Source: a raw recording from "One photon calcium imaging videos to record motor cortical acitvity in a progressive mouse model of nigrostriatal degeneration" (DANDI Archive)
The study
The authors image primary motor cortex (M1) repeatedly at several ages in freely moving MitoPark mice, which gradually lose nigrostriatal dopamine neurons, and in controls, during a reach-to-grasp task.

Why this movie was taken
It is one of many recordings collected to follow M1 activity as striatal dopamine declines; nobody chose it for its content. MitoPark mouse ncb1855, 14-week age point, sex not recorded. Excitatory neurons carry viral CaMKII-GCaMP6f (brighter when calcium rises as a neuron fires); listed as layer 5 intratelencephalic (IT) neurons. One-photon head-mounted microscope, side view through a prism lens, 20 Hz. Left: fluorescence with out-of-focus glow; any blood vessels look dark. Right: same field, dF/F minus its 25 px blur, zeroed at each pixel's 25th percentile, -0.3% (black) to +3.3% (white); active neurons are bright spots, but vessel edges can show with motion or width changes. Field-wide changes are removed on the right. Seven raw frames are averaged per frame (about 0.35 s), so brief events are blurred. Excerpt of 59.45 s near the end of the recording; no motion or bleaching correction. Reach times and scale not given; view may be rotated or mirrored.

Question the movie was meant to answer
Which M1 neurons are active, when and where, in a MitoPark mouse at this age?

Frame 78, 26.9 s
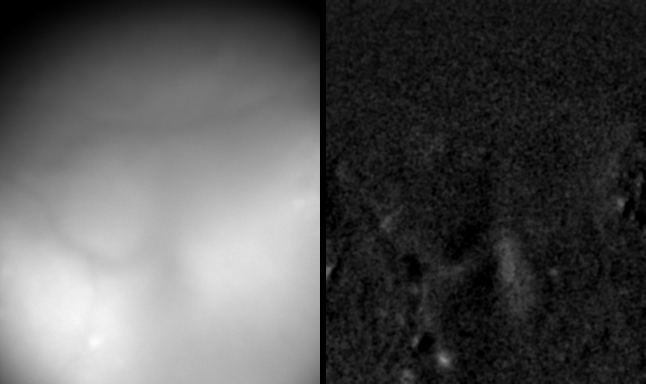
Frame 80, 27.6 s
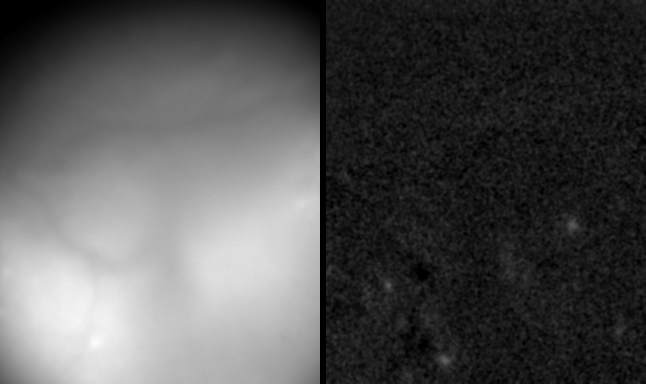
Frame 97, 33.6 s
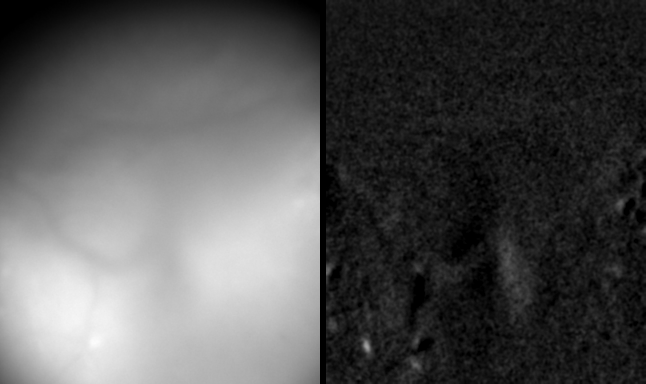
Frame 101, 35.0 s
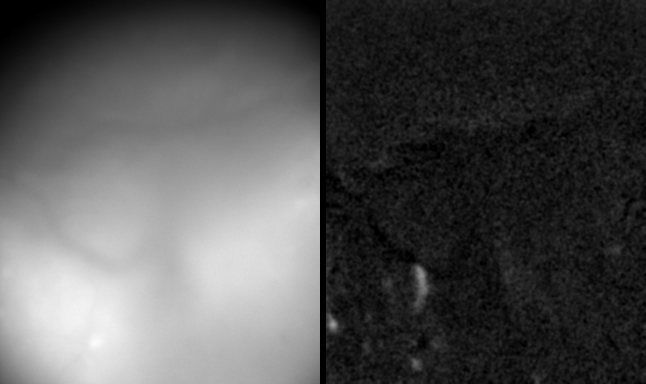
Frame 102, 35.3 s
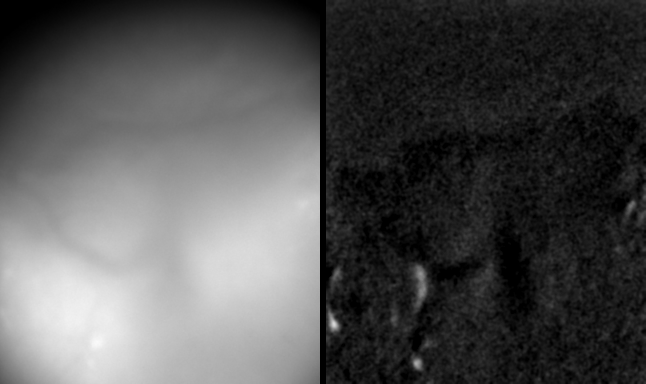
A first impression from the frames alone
One small vessel branch switches between dark and bright states lasting seconds, independently of lasting tissue displacement. Seen: the branch is dark around 27-33 s, turns into a bright crescent at 33.9-34.3 s, stays bright to about 39.9 s, and is dark again at 42.3-44.1 s. The crescent holds its place when the tissue shift reverses at 35.3 s and when the picture is still at 37.8 s. Known: haemoglobin absorbs excitation and GCaMP emission, so fewer red cells or a narrower lumen unmasks the glow behind. Inference: a brief flow interruption, a red-cell-poor stretch or a local narrowing, in a recording made for neurons. If common, one-photon calcium recordings could carry capillary flow information as well as false 'cells'.

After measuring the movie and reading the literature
A tiny vessel's shadow fades for six seconds
In one recording made to watch neurons, the dark shadow of one small blood vessel deepened, lost about two thirds of its depth for about six seconds along its first stretch, and then returned, probably because that stretch held less blood pigment, though flow was not measured.

First, what is missing: flow, lumen width and red cells were not measured, and this file cannot give them. What follows is one event, in one branch, in 1 of 6 movies.

A one-photon calcium recording sees vessels as shadows, because haemoglobin absorbs the glow of labelled tissue (established knowledge). Here a thin branch beside the main group of active neurons changes its shadow while the parent vessel does not.

The first reader's observation holds. Registered contrast deepened from about -1.3% to -2.1%, rose to about -0.5% within two or three frames at 33.9-34.3 s, stayed there or higher for about 6 s, darkened again by about 41 s and returned to its usual level by about 45 s. The word "bright" is too strong for most of the stretch: about two thirds of the preceding shadow was missing, and at rows 278-294 the vessel outshone its fitted background in 0 of 171 frames. Near the parent vessel contrast is slightly positive, where background is hard to estimate.

Could processing have made it? The dF/F zero point and 25 px blur could not, since the raw panel shows the fading. Seven-frame averaging hides moving red cells and fast steps but cannot make a 17-frame state. The excerpt limits counts: about 59 s per movie. Displacement is unlikely: the branch is clear at opposite shifts and dark at comparable ones, with main vessel and distal branch steady.

The event is therefore most likely vascular. Calcium in an overlying process would not darken the branch before and after, though it could add to the positive contrast at the mouth. Clearing starts at the take-off, one frame earlier than further down; frame 99 shows brief clearing beyond; at the end a dark patch splits the clear stretch. I infer a red-cell-poor column held for seconds. Narrowing, or a white cell with a plasma gap, remains possible: shadow width did not change (8.25 and 8.35 px), but blur probably sets it.

Against a stall: temporal noise does not differ between states. Patterns repeat more between frames in the event states, but that test is biased. Both large steps lie at movement bouts; 8 of 10 bouts had changes of 0.37 or less, so movement may be trigger or coincidence.

No comparable switch appeared on 12 traced paths in five other movies (largest sustained loss 32%). Nothing here bears on dopamine loss.

The source preprint, read in passages, treats neuronal traces and discards artefacts by hand. The nearest work opened, PMC10495839, shows dye-imaged stalls mostly under 8 s. What is left as new is the setting: one such event in a neuronal head-mounted recording.

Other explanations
1. Narrowing of the first stretch (branch mouth, precapillary sphincter or mural cells), about 28%. For: starts at the take-off; lasts seconds. Against: 35-40 px are affected; changes take 1-3 frames; the darker states need dilation too; two-spot ending. FWHM unchanged (8.25 and 8.35 px), but this is probably blur-limited and cannot exclude it. Untested: lumen diameter.
2. White cell at the mouth with a plasma gap beyond, about 10%. For: first clear spot is at the mouth (98). Against: no cell resolved.
3. Calcium in a cell or process over the vessel, about 9%. For: positive contrast at rows 272-276; neighbouring cell (90,362) is active from about frame 107; residual centre moves 0.8 px. Against: 0 of 171 frames exceed background at rows 278-294; vessel-shaped; darker-than-usual states before and after; correlation with that cell 0.20.
4. Motion, focus or processing, about 3%. For: both large steps lie at movement bouts. Against: 8 of 10 bouts give changes of 0.37 or less, while two give +1.82 and -1.16; visible in raw fluorescence; state survives opposite and small shifts; other vessels steady. Movement as a trigger of a vascular change is untested (2 of 10 bouts).

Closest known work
Nearest, opened in passages: PMC10495839, Bessel two-photon imaging of capillary stalls; red-cell shadows stay still and most stalls last under 8 s. Same: seconds-long change in red-cell shadows along one vessel. Differs: labelled plasma, resolved shadows, proven stalls, about 200 capillaries per volume; here one event, no flow measured.
PMC12340613 (opened in passages): brief capillary stalls and oxygen drop in awake mice. Same time scale; differs in proven stalls.
PMC6971292 (opened in passages): precapillary sphincters at branch mouths of penetrating arterioles; constriction reduces red-cell flux and haematocrit. Same kind of site possible; vessel type here unknown.
PMC12119086 (opened in passages): haemodynamic occlusion in widefield and two-photon sensor imaging. Same optical principle; no switching branch in the passages read.
PMC6327063 (opened in passages): miniature microscope with separate haemoglobin and speckle channels; red-cell movies in mouse ear.
Not opened: PMC8962364, PMC12634987.
Left as new: only that one such event is visible, without dye, in the GCaMP background of a head-mounted one-photon recording.

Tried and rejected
Phase-correlation registration failed on the library version; replaced by least-squares translation. Two automated ridge scans failed the positive control: they missed this branch, and their hits lay mainly among active cells in the two control movies. They are not used for or against. Hand-traced, snapped centrelines passed the control. Test of halted flow by temporal SD: no difference. Pattern-repeat test: higher in the event states, but biased by deviation size. Shadow-width test for narrowing: no change, probably blur-limited. No scale is recorded, so no speed or diameter is given.

